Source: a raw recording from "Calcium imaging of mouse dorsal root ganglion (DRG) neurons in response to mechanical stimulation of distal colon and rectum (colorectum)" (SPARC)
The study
The collection was made to characterise how sensory neurons serving the colorectum respond to mechanical and chemical stimuli, and to map where they lie in thoracolumbar and lumbosacral ganglia. It holds many recordings; nobody chose this one for what it shows, and it may be uneventful.

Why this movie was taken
It records a live ex vivo T12 ganglion, still connected to the colorectum, from mouse 20200923 (saline group). The file name indicates graded distension (steps from 15 to 60 mmHg); onset times are not recorded. VGLUT2 neurons express GCaMP6f (brighter when calcium rises); only a small share of a ganglion's neurons serve the colon. Widefield. Left: fluorescence as deposited, reduced in size. Right: same field, aligned, each spot's rise over its baseline relative to its surroundings (black none, white 5%), lightly smoothed in space and time; it hides field-wide changes, and movement, focus shifts or debris can light it up. Rings or crescents during shifts are probably dust. One frame in 7 of 1225 was kept (175), so brief events can be missed. No time stamps or reliable scale; complete recordings of this series last about 30 to 35 s.

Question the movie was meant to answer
Do any neurons in this ganglion change calcium during colorectal distension and, if so, which, where and when?

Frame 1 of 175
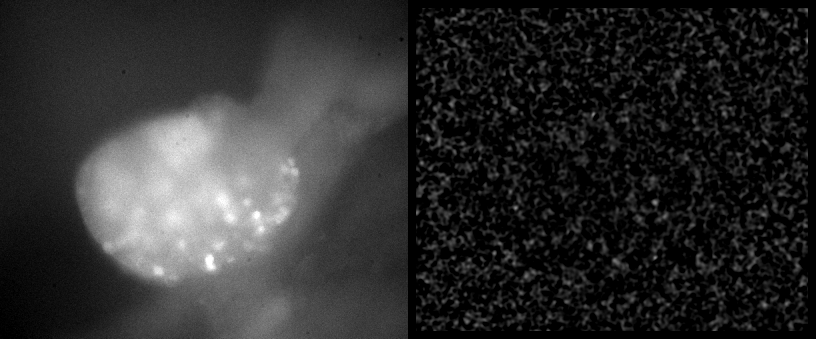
The T12 dorsal root ganglion houses the cell bodies of sensory neurons, each sending one axon branch to the periphery and another to the spinal cord. Colonic afferents at this level typically travel in the splanchnic nerves. When distension stretches the gut wall, mechanically gated channels depolarise their endings; if spikes invade the soma, voltage-gated calcium channels open, and GCaMP6f in the VGLUT2 neurons brightens within a fraction of a second, then fades over a second or so. Graded pressure steps should therefore recruit low-threshold afferents first and high-threshold, probably nociceptive, ones later, though only a few cells here are likely to serve the colon.

The ganglion appears as a glowing ovoid continuous with a paler trunk, probably nerve or root. Discrete bright somata cluster along one margin and the end nearest the trunk, while neurons deeper down blur into a haze. That steady brightness cannot be read as firing: it may reflect high GCaMP expression, raised resting calcium, damaged cells or simply being in focus. The relative-rise map shows only fine speckle, as dense outside the ganglion as within it, so no neuron stands out as responding. The ganglion looks quiet at this moment, and whether the colon is already under pressure is unknown.

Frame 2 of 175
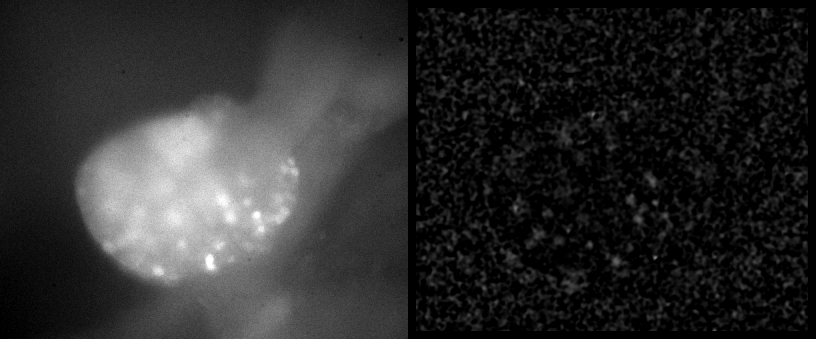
The ganglion remains essentially quiet, with at most a faint, shared lift in several cell bodies and no clear calcium transient. Soma-sized patches now emerge weakly on the relative-rise map, several of them over in-focus neurons at the end near the trunk and along the lower margin, others over the hazier interior. They stand out partly because the speckle around them has dimmed, probably as temporal smoothing takes in more frames, so they may have been present but buried before.

Each patch is far below the map's 5% ceiling, and the somata look unchanged in the raw fluorescence. A distension volley should pick out a few colonic afferents with a sharp rise. Weak elevation scattered over many cells fits better with slightly higher resting calcium, early bleaching of the indicator or a tiny focus shift. Low-rate spontaneous firing is possible, but only growth or decay in individual cells would support it.

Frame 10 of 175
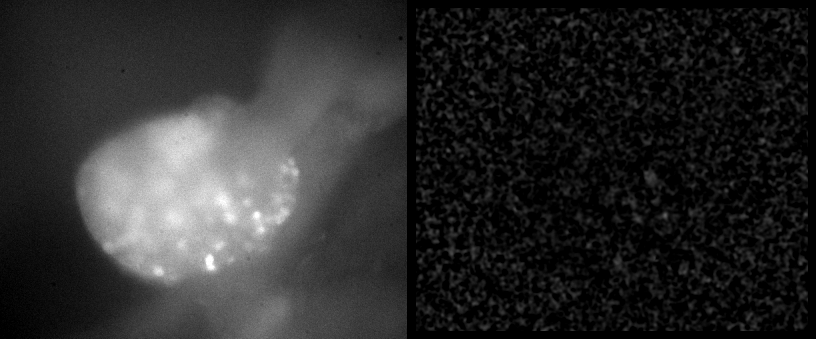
The ganglion is probably tugged by the first pressure step during this interval, and no neuron answers it. At about frame 8 it moves against the fixed dust by roughly a tenth of a soma width and stays displaced. The same jump comes at the same moment in two other recordings of this ganglion and in a T13 ganglion from another mouse, which points to the protocol rather than drift. Pressure is not recorded, so the step is inferred.

The faint elevations over several cell bodies fade together, in step with field-wide dimming and the shift, which fits bleaching, focus settling or resting calcium relaxing better than separate firing. One soma-sized patch near the trunk end stays just above the speckle.

A small dim cell beside the brightest trunk-end soma rises by about 2 to 3% at frame 5 and fades within a second. This begins before the shift and is barely above noise, so it is at most weak spontaneous firing.

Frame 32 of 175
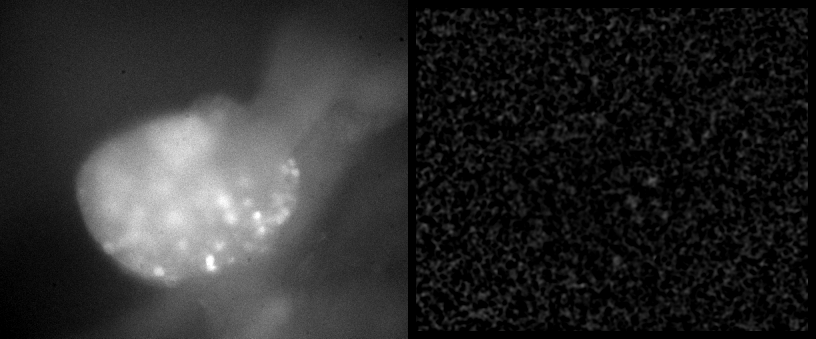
The ganglion is held displaced for almost the whole interval, probably by the first pressure step, yet no neuron produces a distension-like calcium transient. Against the fixed dust it stays about a tenth of a soma width from its starting place until about frame 31, then moves most of the way back. That is about 24 frames since the jump; the same laboratory's published protocol held each pressure for 5 s (PMC6513768), which would make each kept frame about 0.2 s.

The cell body near the trunk end that stayed just above the speckle keeps a faint elevation for about half the interval, weakens, and is visible again at the end, when neighbouring in-focus somata also show faint patches. They reappear together as the tissue moves back, so returning focus explains them better than shared firing. A lowest step near 15 mmHg would be expected to recruit only low-threshold afferents; none is detectable in this plane.

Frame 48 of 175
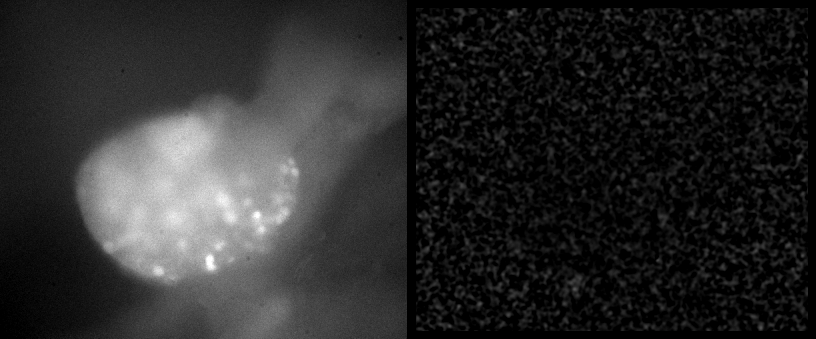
The ganglion rests briefly and is then displaced again, probably by a second pressure step, without any neuron being recruited. For about 8 frames it sits near its starting position, and the faint patches over the trunk-end somata and the brightest lower-margin cell are visible. At about frame 40 it moves against the fixed dust once more, slightly farther than before, and the patches fade into the speckle without peaking. Their link to position fits focus better than slow tonic firing.

Soon after the shift, one diffuse patch appears at the ganglion's lower edge, beside a bright soma, and holds its place for about a second. A small calcium rise in an out-of-focus neuron is possible, but the patch stays weak, lacks a sharp onset and lies on a bright edge that has just moved, so movement is the likelier explanation.

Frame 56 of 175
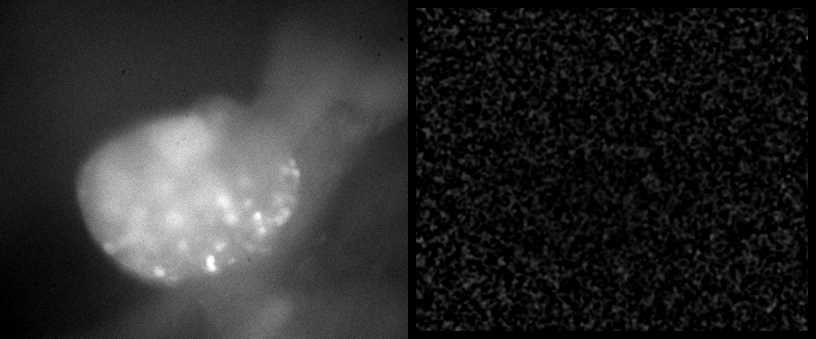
The ganglion remains unrecruited while it stays displaced, probably still under the second pressure step: no VGLUT2 neuron shows a calcium transient, and the in-focus somata hold their brightness relative to the tissue. The diffuse patch at the lower edge is still there at first but sinks into the speckle within about half a second. It never peaked, so its disappearance adds no support for firing. Calcium clearance after a few spikes could fade that fast, but so would small further settling of the bright edge, since the ganglion has not yet moved back.

By the end, a faint soma-sized patch lies over a dim, slightly out-of-focus cell body in the trunk-end part of the ganglion. It is barely above the flicker and seen only at the last moment, so it is not yet a response. If distension were driving that neuron, the patch should climb well above its surroundings over the next few frames.

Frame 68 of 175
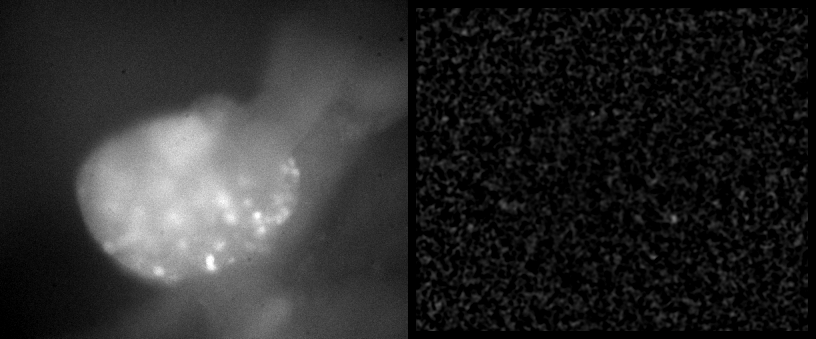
One small neuron probably begins a brief calcium transient at the end of this interval, just after the ganglion is released. The ganglion moves back toward its starting position at about frame 64 to 65, probably the end of the second pressure step, and no cell rose while it was held. The dim trunk-end patch flagged last time is lost in the speckle almost at once.

About three frames after the return, a compact spot climbs to about 3% above its surroundings, present in the raw fluorescence too. It is centred about one soma width from the brightest trunk-end soma, where the weak rise before the first shift also lay, so it is probably a separate small, dim or partly hidden cell. The steady bright neighbour does not rise with it, which favours calcium entry over movement. A fainter, diffuse patch over the hazy far interior appears at the same time and fits returning focus better. Because the spot follows the release, it could be spontaneous or an after-effect of distension.

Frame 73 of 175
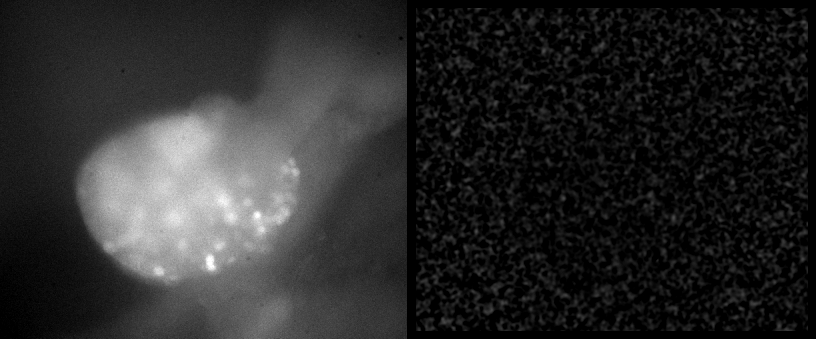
The small trunk-end neuron completes a brief, probable calcium transient while the rest of the ganglion stays quiet. Its rise beside the brightest soma holds near 3% for about three frames, roughly half a second, and falls to between 1 and 2% by the end. GCaMP6f releasing calcium after one or a few spikes would fade like this, and the same indicator resolves single spikes up to about 4 Hz in this kind of preparation (PMC6513768). The neighbouring bright soma does not follow it, and the decline begins while the ganglion is resting near its starting position, so movement is an unlikely cause.

The diffuse patch over the hazy far interior fades over much the same period. It lies where brightness changes with the ganglion's position, so focus remains the better explanation there. At the last frame the ganglion shifts again, probably the onset of a third pressure step. The transient therefore began and was fading before that stimulus, so this step did not evoke it.

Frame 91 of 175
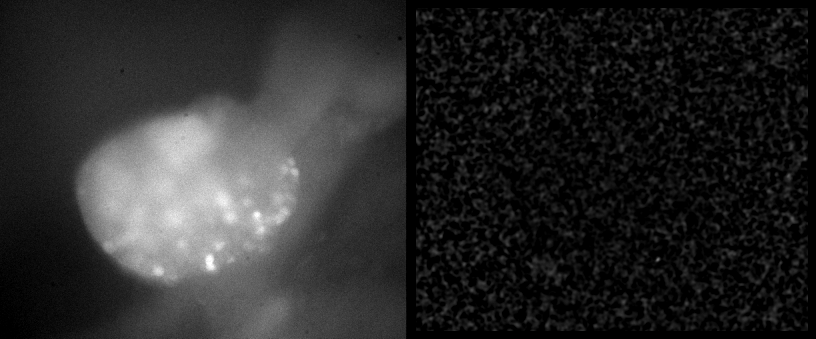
The ganglion is held in a third displacement, probably the third pressure step, and still no cell body fills with a calcium rise. It lies a little farther from its starting position than in the second hold, about a seventh of a soma width away against the fixed dust, while the in-focus somata show no brightening. A pressure in the noxious range should add high-threshold afferents, so either they are absent from this plane or they stayed silent.

The pinpoint at the lower margin, between the brightest marginal soma and the trunk-end cluster, appears within a few frames of the shift and persists to the end. It is a dark dust speck on the optics seen against tissue that has moved: the same point lights in recordings of another ganglion, so it is not a neuron.

A faint diffuse patch also comes and goes farther along the lower edge, away from the trunk, and fits edge movement better than recruitment.

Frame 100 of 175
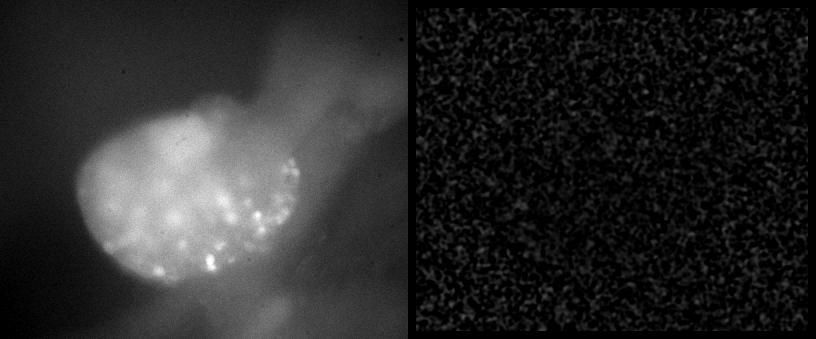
The ganglion is released from its third displacement, probably as the third pressure step ends, and no neuron has been recruited. It moves back toward its starting position at about frame 97 to 98, after some 25 frames, the same duration as the previous hold. A colonic afferent driven by that pressure should have shown a raised soma that fell on release; none does.

The lower-margin pinpoint holds until the release and is gone immediately afterwards. Its timing follows the tissue's position rather than calcium clearance, as expected for dust. The diffuse patch along the lower edge also sinks into the speckle, as edge movement relaxing would.

At the last moment, a very faint patch appears over the hazy far interior, barely above the flicker and with no clear brightening in the raw fluorescence. Coming just after the return, it could simply be that part of the tissue refocusing; an out-of-focus neuron starting to fire would have to keep climbing.

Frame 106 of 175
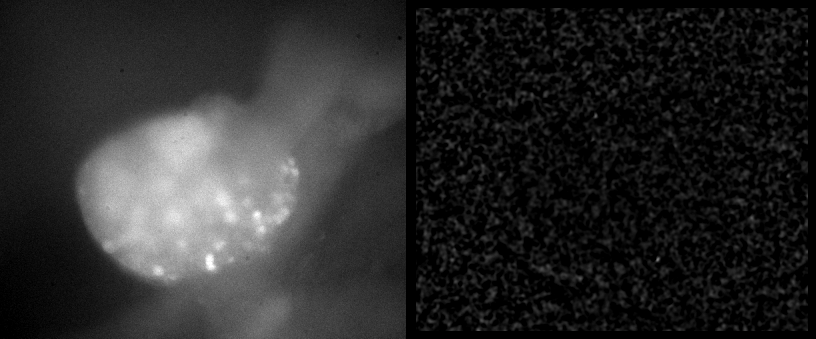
The ganglion rests and is then pulled again, probably by the fourth and highest pressure step, with no neuron recruited. While it is near its starting position, the faint patch over the hazy far interior and at least two somata toward the trunk end lift together by only 1 to 2%, peaking around frames 102 to 104, and drop as the shift begins. Brightness that tracks position in several distant places fits focus better than shared firing.

At about frame 105 the ganglion jumps against the fixed dust. A thin streak traces its lower edge, and the dust pinpoint lights again near the lower margin. The jump follows the earlier ones at the same spacing, and it recurs at this moment in other distension recordings, so the protocol is a better explanation than perfusion or general drift. The colon is probably pulling through its attached nerve or mesentery, though a jolt to the preparation from the pressure system is also possible.

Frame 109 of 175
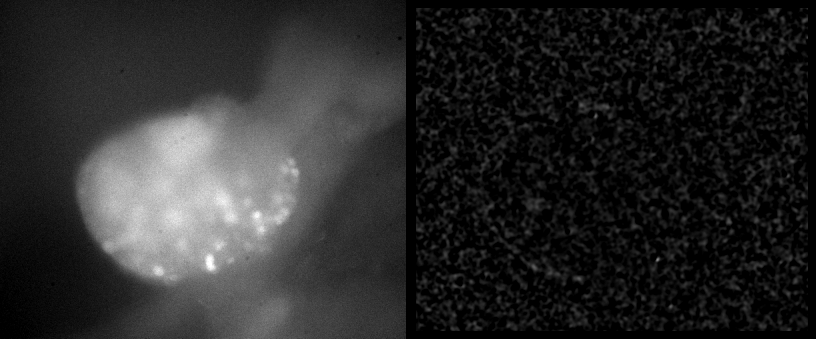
The ganglion finishes moving into its largest displacement so far, and no VGLUT2 neuron shows a recognisable calcium transient. Against the fixed dust it settles about a fifth of a soma width from its starting position. The thin streak along the lower edge persists, and by the second half a short, faint band also lights along the upper edge near the trunk. A simple sideways slide should brighten one edge and darken the opposite one, so rises on both sides fit better with a small tilt, focus change or slight stretching added to the slide. A stronger pull from a more distended colon is the likely cause.

The lower-margin pinpoint holds steady, as dust would while the tissue stays displaced. A faint, roughly soma-sized patch emerges over the hazy far interior at the end. An out-of-focus neuron starting to fire is possible, but the patch is barely above the flicker and coincides with the edge signals, so movement or focus is the likelier cause.

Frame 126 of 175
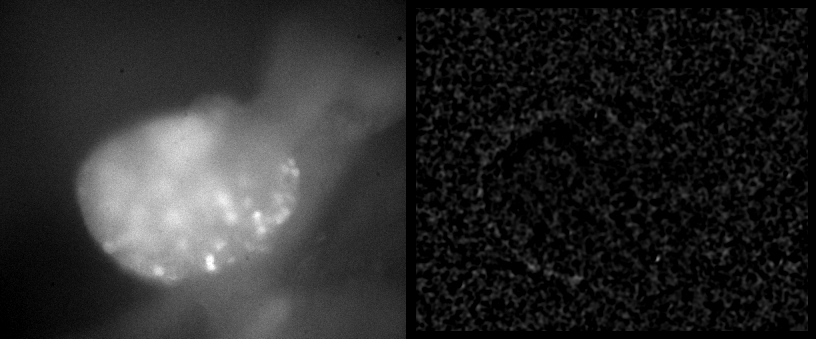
The ganglion is held at its largest displacement and slightly altered focus, probably by the highest pressure step, and no individual neuron responds. The rise along its lower and upper edges weakens about midway, then returns and extends around the free end, away from the trunk, with a dark band just inside the upper part of this rim. Colonic afferents firing would light separate cell bodies, whereas a thin rim following the capsule fits blurring, slight spreading or tilt. Several in-focus somata toward the trunk end stand out from their surroundings 1 to 2% less than at rest, the opposite of calcium entry and as expected if focus has changed.

The brightest part of the rim, beside a lower-margin soma, strengthens with the rest of it, so it is not separate evidence of calcium entry. The patch over the hazy far interior is lost early without climbing. The displacement itself hardly changes, so the rim's waning and return probably reflect small unsteadiness in tilt or focus. The pinpoint of dust stays lit.

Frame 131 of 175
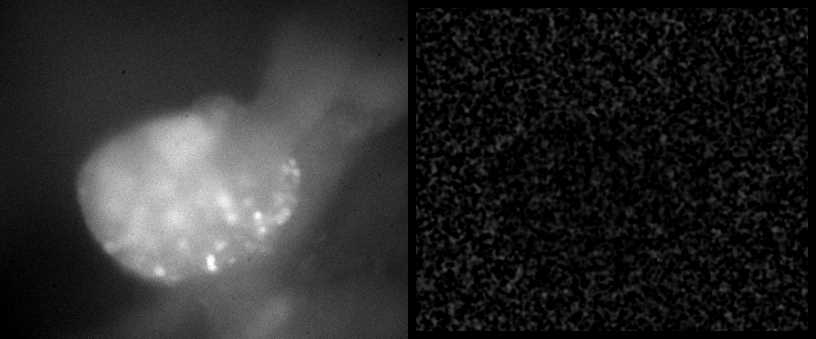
The ganglion is released, probably as the highest pressure step ends, and no VGLUT2 neuron is left with a calcium rise. At about frame 130 it moves abruptly most of the way back against the fixed dust, some 25 frames after the jump, the same duration as the earlier holds. The rim signal weakens around the free end while briefly strengthening along the upper edge, then the upper and lower parts both sink almost to the speckle, with the dark band inside the rim filling in. The brightest part, beside the lower-margin soma, disappears with the rest, confirming that it was not a separate response.

A held displacement with a sudden end fits a pressure release much better than drift or a slow colonic contraction. The dust pinpoint is lost over the same period. No soma brightened during the hold and fell on release, so no firing driven by the strongest stimulus is detectable in this focal plane.

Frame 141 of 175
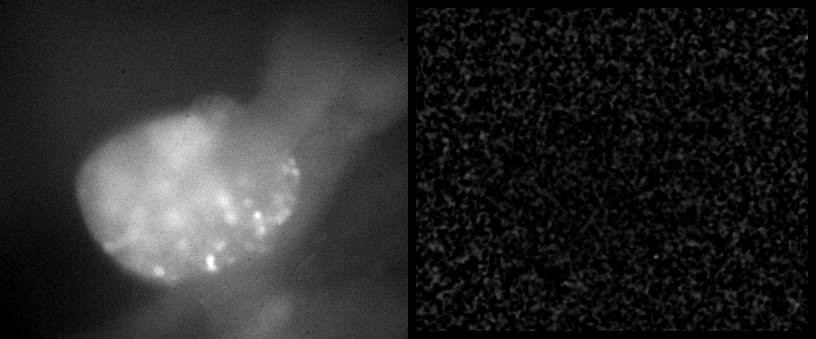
The ganglion stays quiet for about 2 s as it creeps the rest of the way toward its starting position: no VGLUT2 neuron shows a calcium transient, and the in-focus somata keep their brightness. The fast return has been followed by a slow sideways relaxation against the fixed dust, as stretched tissue recovering from a pull would show, and no delayed rise follows in any cell body. The rim signal does not return, and faint patches near the free end last no longer than the flicker.

The dust pinpoint reappears at the end, at the lower margin between the brightest marginal soma and the trunk-end cluster, and a dark speck at the image border also gives a signal, both as expected on tissue that is still moving slightly. The colon is probably no longer under pressure, so the silence here is a resting baseline; weak activity in deeper, blurred cells could still be missed.

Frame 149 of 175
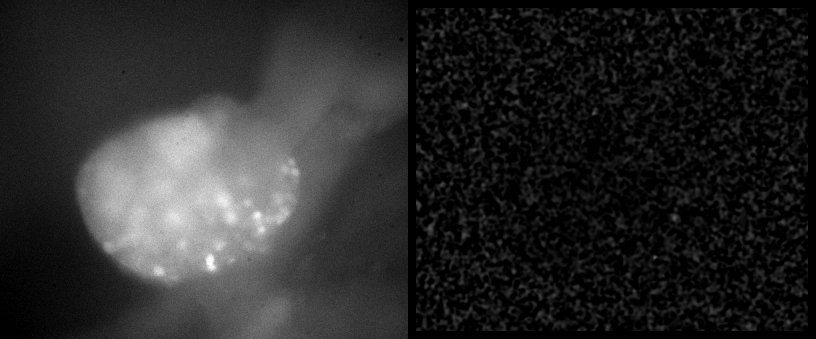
One small neuron probably begins a second transient at the very end of an otherwise quiet interval. Over about 1.5 s the ganglion has almost settled, no rim signal returns, and no other VGLUT2 neuron rises.

At the last frame, a small patch appears in the trunk-end cluster, beside its brightest soma and exactly where the compact spot came and went earlier. The raw fluorescence there rises by about 2.5% in a single frame, a fast onset that suits calcium entry during spikes. A tiny shift of a bright cell edge could brighten one flank, but the tissue is nearly still at this moment and this cell did not change when the whole ganglion was displaced, so movement is less likely. The colon has probably been off pressure for about 4 s, so distension is not an obvious trigger; spontaneous firing is the simpler guess. The dust pinpoint fades and returns over the same interval and carries no information about the neurons.

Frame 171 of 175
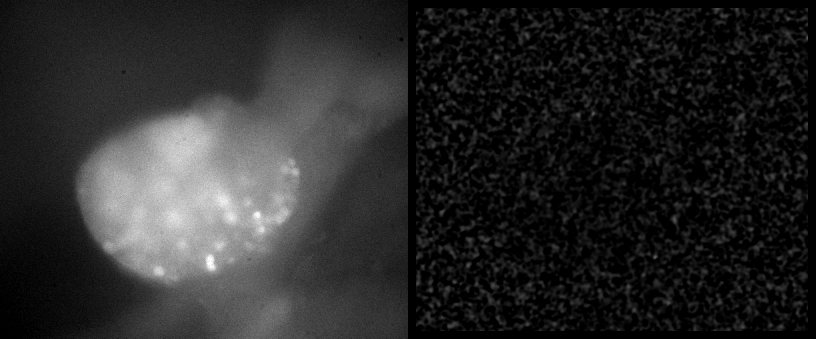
The small neuron beside the brightest trunk-end soma very probably fires, giving the clearest calcium transient of the recording and then a weaker one. Its fluorescence holds near 3% above its surroundings for about four frames, jumps to 5 to 6% at frames 153 to 154, then declines to near baseline by about frame 161, about 2 s in all. Two closely spaced bursts, with calcium cleared afterwards, would produce this step and decay. At about frame 168 the same spot rises again to about 3% and is fading at the end.

The rise is visible in the raw fluorescence, lies about one soma width from the steady bright cell and covers an area somewhat smaller than that soma, so a small or partly covered neuron is likely. No rim signal appears, and the bright neighbour does not rise. Both transients come seconds after the last apparent pressure release, so they are probably spontaneous, though delayed after-discharge in a colonic afferent cannot be excluded. The rest of the ganglion shows no comparable event.

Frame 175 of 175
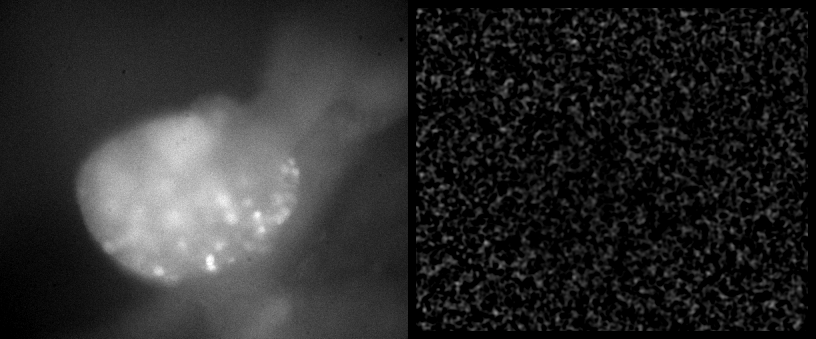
The ganglion ends the recording quiet, as the small trunk-end neuron clears the calcium from its last weak rise. Over these final frames, less than a second, its signal falls from about 2% to baseline, with no new onset, and no other VGLUT2 neuron shows a rise. No rim signal suggests another tug. The speckle strengthens at the very end, but equally inside and outside the ganglion, as expected when temporal smoothing runs out of frames, so it is not late recruitment.

Across the movie, this one cell is the only convincing source of calcium transients, and none of its rises fell while the ganglion was displaced. It was therefore probably active on its own rather than driven by distension. Colonic afferents may be few here, lie in deeper, blurred tissue or in another focal plane, or have stayed below threshold, so their silence does not show that T12 lacks them.

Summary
Colonic afferents in T12 should turn wall stretch into spikes. Spikes that reach the cell body admit calcium, which brightens GCaMP6f and is then cleared. Pressure is not recorded, but the ganglion moved against fixed dust in four held displacements, the last the largest (frames 8 to 31, 40 to 64, 73 to 97 and 105 to 129). Two other recordings of this ganglion and one T13 recording from another mouse show the same timing, so these are probably the four pressure steps. If each lasted 5 s, as in the laboratory's published protocol (PMC6513768), a kept frame is about 0.2 s and the steps began near 1.5, 8, 14.5 and 21 s. No neuron rose and fell with them. One small cell beside the brightest trunk-end soma had transients between or after the steps: about 3% at frames 67 to 72, up to 6% at 149 to 160 and about 3% at 168 to 171, with a doubtful weaker rise at frames 5 to 8. The rest of the ganglion stayed quiet while the whole field slowly dimmed.

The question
In this focal plane, no neuron shows a clear calcium response to distension. One neuron does change calcium: a small, dim cell at the trunk end, next to the brightest soma there. Its clear rises are present in the raw fluorescence, are not shared by its bright neighbour and fall outside the inferred steps, so it was probably spontaneously active; an after-discharge following release is not excluded. The rim signal of frames 105 to 129 is movement and focus, and the lower-margin pinpoint is dust. Several in-focus somata lost 1 to 2% of their contrast in the last step, as a focus change would cause. Rises of about 1% or less, deep or blurred cells, saturated cores of the brightest somata, brief events between kept frames and field-wide changes could all be missed.

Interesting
1. The trunk-end cell fired, if these are spikes, only when the colon was apparently off pressure. Chance is a real possibility with so few events; spontaneous activity, after-discharge or suppression during distension would look alike. Confidence that it is a real transient is high, and in any link to pressure low. Longer recordings with logged pressure and repeated steps would test the link; tetrodotoxin should abolish spike-driven rises.

2. The ganglion's four displacements probably report the distending colon pulling through its attachments. The movement is certain and its timing repeats, but a jolt from the pressure system could also do it. Colonic contraction is less likely, because such abrupt holds repeat on a fixed schedule. Logging pressure and repeating the steps with the colon bypassed or its attachments slackened would separate the causes, and the shifts could then serve as a stimulus clock for recordings that lack one.

3. A few somata at the lower margin and trunk end stay steadily bright. They may be high expressers, superficial cells, or damaged neurons with raised resting calcium. The brightness is clear; its cause is not. A focal series, a viability dye and a final potassium challenge would distinguish these, and show whether silent neurons could respond at all.

